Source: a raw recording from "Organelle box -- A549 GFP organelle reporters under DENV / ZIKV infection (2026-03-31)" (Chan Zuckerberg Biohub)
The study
Live A549 human lung adenocarcinoma cells, each well carrying one GFP-tagged organelle marker, were imaged in 3D every 6 hours on a spinning-disk confocal. The conditions were dengue virus, Zika virus and two uninfected replicate wells.

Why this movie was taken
It is one of 18 uninfected control fields (wells A5 and B5) for the CLTA marker, for comparison with 9 dengue and 9 Zika fields. This field is in well B5; no virus was added. Left panel: GFP-tagged CLTA, a marker for clathrin-coated vesicles, in grey, as a maximum projection that may not span the cells' whole depth. Right panel: label-free phase of the same field, one plane, reconstructed from brightfield. There is no nuclear or membrane stain channel in the movie. Only 4 frames, at 0, 6, 12 and 18 h after the first; cells can move, divide or detach unseen between them. Scale 0.352 µm per pixel. Contrast is fixed, with gamma 0.7, and the brightest parts can saturate; bleaching, drift and focus are not corrected. Fields of one well may overlap. The field was not chosen for what it shows and may be uneventful.

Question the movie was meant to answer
Without virus, how do the distribution and brightness of the CLTA signal, and the cells' number, shape and arrangement, compare across the 18 h?

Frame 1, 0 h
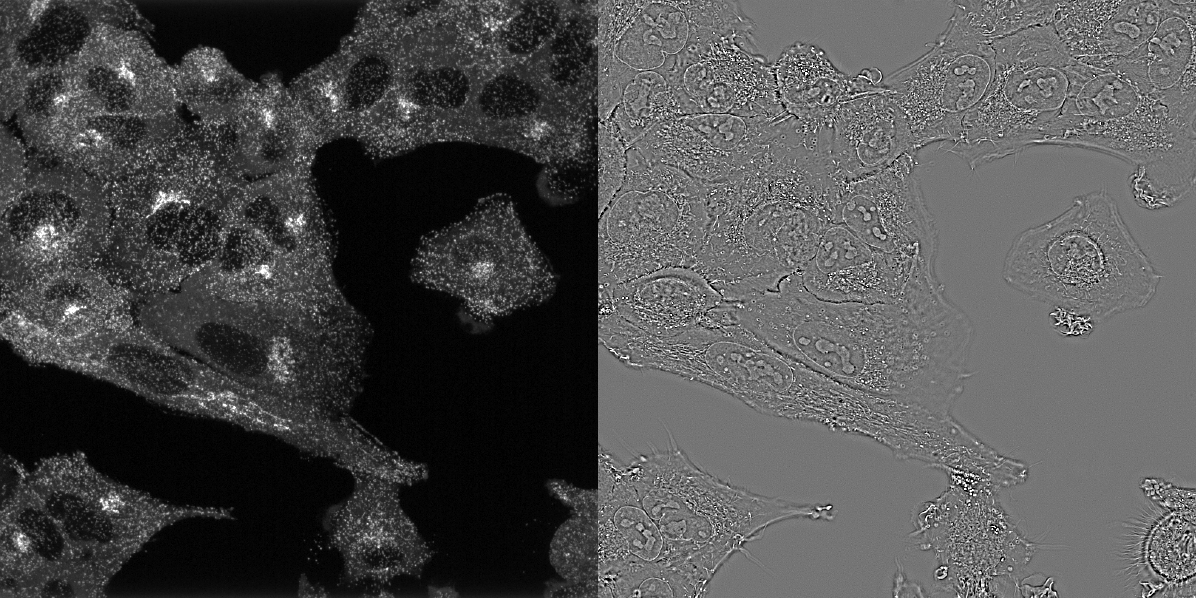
These A549 lung epithelial cells are running clathrin traffic at two main sites, which GFP-tagged clathrin light chain A makes visible. In mammalian cells generally, clathrin coats bud cargo inward from the plasma membrane and also sort cargo at the trans-Golgi network and endosomes, while uncoated triskelia wait in the cytosol. Dengue and Zika commonly enter by clathrin-mediated endocytosis, so this virus-free field tests how much the pattern shifts through growth and movement alone.

At the start the cells look healthy and interphase for the most part, with smooth nuclei and distinct nucleoli in phase. Most carry scattered puncta, probably coated pits and vesicles, plus a dense cluster beside the nucleus, probably trans-Golgi and recycling endosomes. Puncta overlying the dark nuclei fit coats on membrane above or below them, merged by projection.

The cells form a cohesive island around open substrate, and one at its margin spreads a broad, thin lamella with a strong diffuse clathrin pool and fainter puncta. Its elongated neighbour draws its internal clathrin into streaks along its long axis, suggesting membranes aligned with its cytoskeleton. A lone cell has spread in the gap, and a rounded one near the edge bears radiating fibres, perhaps in mitosis or losing adhesion.

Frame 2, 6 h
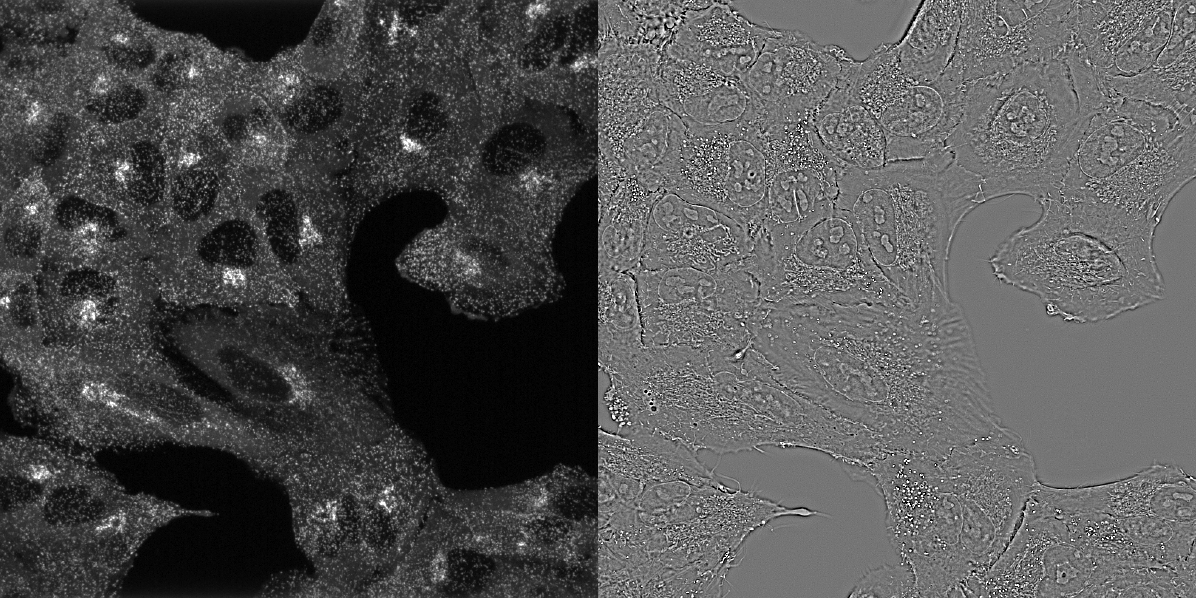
The sheet is closing its open spaces as cells spread, migrate and join neighbours, while clathrin keeps the same two-site layout. The lone cell now touches the sheet, and spread cells occupy the lower edge where the rounded cell stood. That would fit mitotic exit and respreading, but no division was caught. More nuclei are in view, though proliferation cannot be separated from cells moving in.

Most cells still hold a compact juxtanuclear clathrin cluster and widespread puncta, so trafficking membranes appear to keep their organization as the cells rearrange. The broad margin cell has a weaker diffuse clathrin signal and dark, puncta-poor flanks, while radial ridges cross its lamella in phase. It has probably flattened, leaving less cytosol under each area, with actin bundles ordering the margin; lower expression or bleaching could also contribute. Its elongated neighbour's clathrin streak now lies mainly on the opposite side of the nucleus, suggesting its Golgi–endosomal membranes repositioned, perhaps as it changed polarity.

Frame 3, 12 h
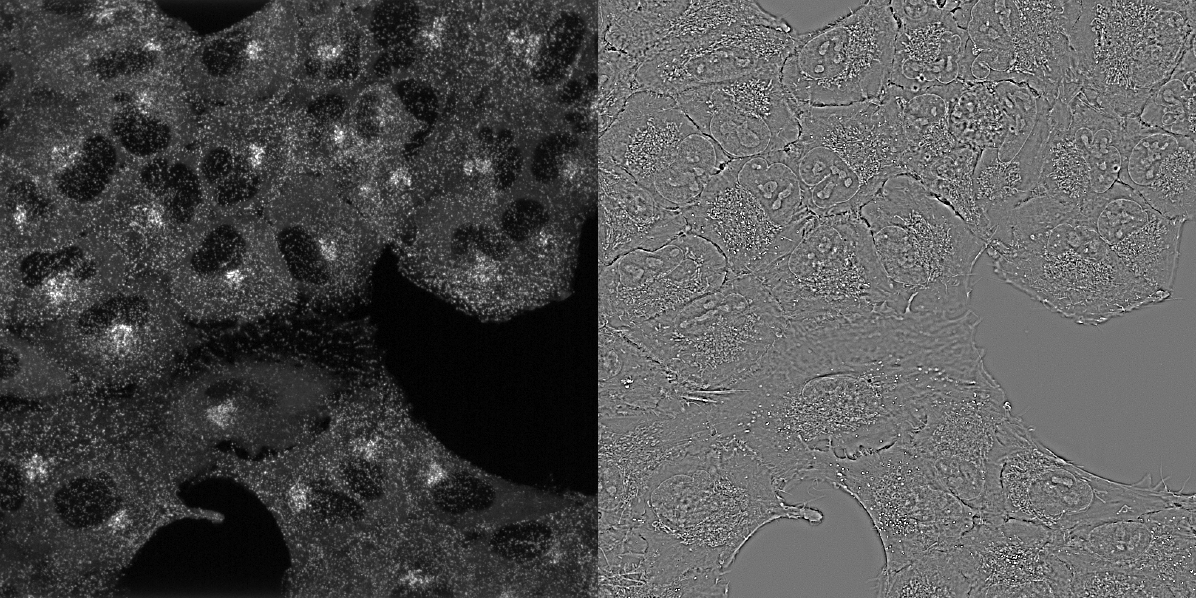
The sheet keeps filling its free space, probably by spreading and migration with some proliferation. The arm of the lower gap has closed, and the former lone cell's cleft against the sheet has sealed. Two nuclei now sit where it had one; division, a binucleate cell or a neighbour moving in would all fit. Phase borders are more distinct among the packed cells, suggesting tighter contacts, though focus could contribute.

The broad margin cell, if followed correctly, has repolarized: its juxtanuclear clathrin cluster has moved from the side facing the large gap to the opposite side of the nucleus. Its thin lamella is still poor in diffuse clathrin, but puncta lie in rows there, matching the ridges in phase, so actin bundles or adhesions probably constrain where coats form or persist. Its scalloped lower border suggests retraction from neighbours. The elongated cell's streak is no longer identifiable. Elsewhere, clusters and puncta persist, so crowding has not visibly disrupted clathrin organization.

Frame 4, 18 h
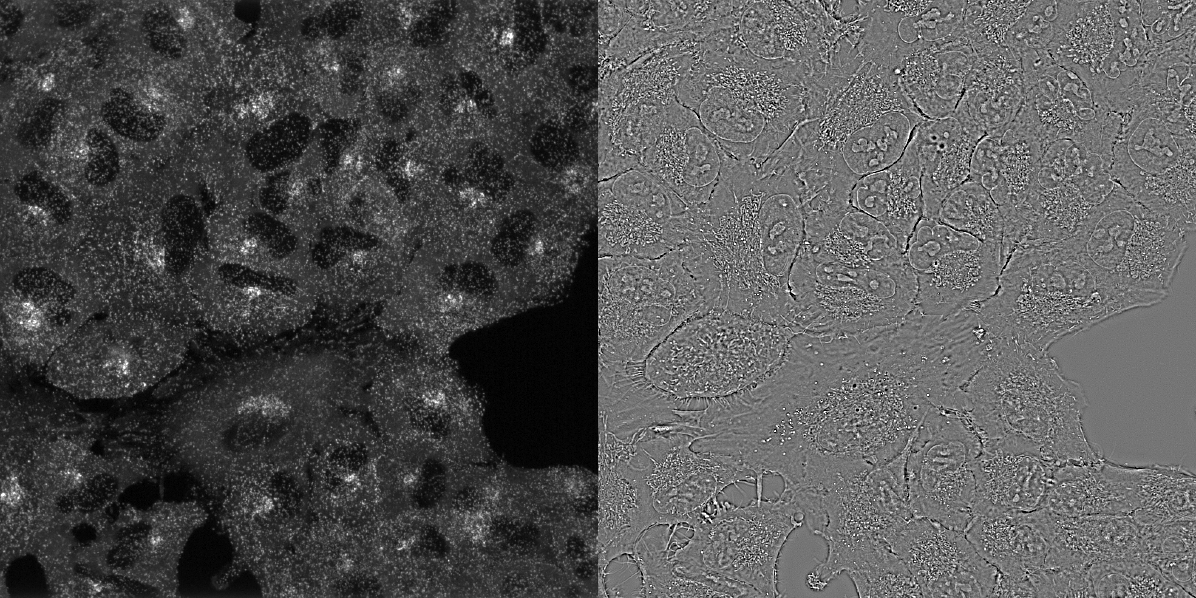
The sheet has nearly closed, with bare substrate down from about 14% to 7% of the field. Cells have advanced into the large gap from its inner end and lower margin. Nuclei rise from about 36 to at least 40, roughly in step with covered area, so average area per cell hardly changes and the tight group of small cells is local crowding. No division was caught.

Closure is uneven. The lower gap has narrowed, but small holes have opened beside it, some crossed by thin strands, probably retraction fibres or lingering contacts under tension. Two cells with smaller nuclei lie among these holes, where one large-nucleus cell lay at 12 h, so unseen rounding and division may have opened them.

The broad cell's clathrin cluster now arcs over the nuclear side facing its lamella, if it is the same cell. The earlier shift was therefore not lasting repolarization; organelles or nucleus may be turning as neighbours push in.

A cell near the left edge has a smooth, compact outline with short radial fibres, probably from contracting. No nuclear void or nucleoli show in it, and a clathrin patch sits centrally. Early mitosis is possible, since CLTA joins the mitotic spindle in U2OS cells [PMC2994903], but a Golgi cluster overlying the nucleus would look similar.

Elsewhere puncta keep almost the same density and clusters persist, but both are somewhat dimmer than at the start, possibly through bleaching or focus.

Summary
These A549 cells build a continuous epithelial sheet while running clathrin traffic at two main sites. Scattered CLTA puncta are probably coated pits and vesicles. A dense cluster beside the nucleus is probably trans-Golgi and recycling endosomes, and a diffuse pool fits unassembled clathrin.

At 0 h the cells form a cohesive island around open substrate, with one lone cell in the gap. By 6 h that cell touches the sheet, and spread cells occupy the lower edge. By 12 h its cleft has sealed and it appears to hold two nuclei. By 18 h cells have advanced into the large gap and crowd locally, although small holes have opened near the lower gap. Bare substrate falls from about 37% of the field to 20%, 14% and 7%, fastest in the first interval.

Spreading, migration and probably proliferation drove this closure, but the 6 h intervals caught no division. Individual cells moved their clathrin clusters around the nucleus, and one broad cell kept a thin, clathrin-poor lamella. Across the population, the two-site pattern lasted throughout.

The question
The movie answers this partly. Without virus, CLTA distribution stays broadly stable: all four frames show juxtanuclear clusters in most cells, and puncta density falls only about 6%. Brightness does decline. The brightest 1% of the cell signal drops about 27% and puncta contrast about 22%, while the diffuse level stays within about 5–10%. Two other uninfected fields, one from each well, dim by a similar amount, so this is a baseline trend to expect in controls. Bleaching, focus, cell thickness or less assembled clathrin could produce it.

Cells in view clearly increase, from about 25 nuclei at 0 h to at least 40 at 18 h, but division and immigration cannot be separated. Covered area grows nearly in step, leaving roughly 1,000 µm² per nucleus throughout. Cells go from spread, irregular shapes with free edges to mostly packed polygons, best seen by comparing 0 h with 18 h. One field cannot establish a difference from infection.

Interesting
1. The broad cell's lamella dims by 6 h and is darkest at 12 h, when its puncta line up with phase ridges; a diffuse pool remains around the nucleus. Actin bundles or adhesions may constrain where coats form or persist, or thinness may simply leave less cytosol. The pattern is fairly clear, the cause uncertain. TIRF imaging of CLTA with actin and paxillin, plus a volume marker, would separate these.

2. The same cell, if followed correctly, carries its cluster toward the large gap at 0 and 6 h, opposite it at 12 h, and over another nuclear side at 18 h. Its Golgi–endosomal membranes may follow changing polarity, or its nucleus may rotate. Confidence is moderate. Imaging every few minutes with Golgi, centrosome and nuclear markers would tell.

3. Strand-crossed holes appear at 18 h in sheet that looked continuous at 12 h. Two cells with smaller nuclei lie among them where one large-nucleus cell had been, so a rounding and dividing cell may have pulled away from its neighbours; contractile tension or a detached cell are alternatives. The holes are clear, the cause a guess. Faster imaging with E-cadherin and a nuclear marker, with and without low-dose blebbistatin, would test this.

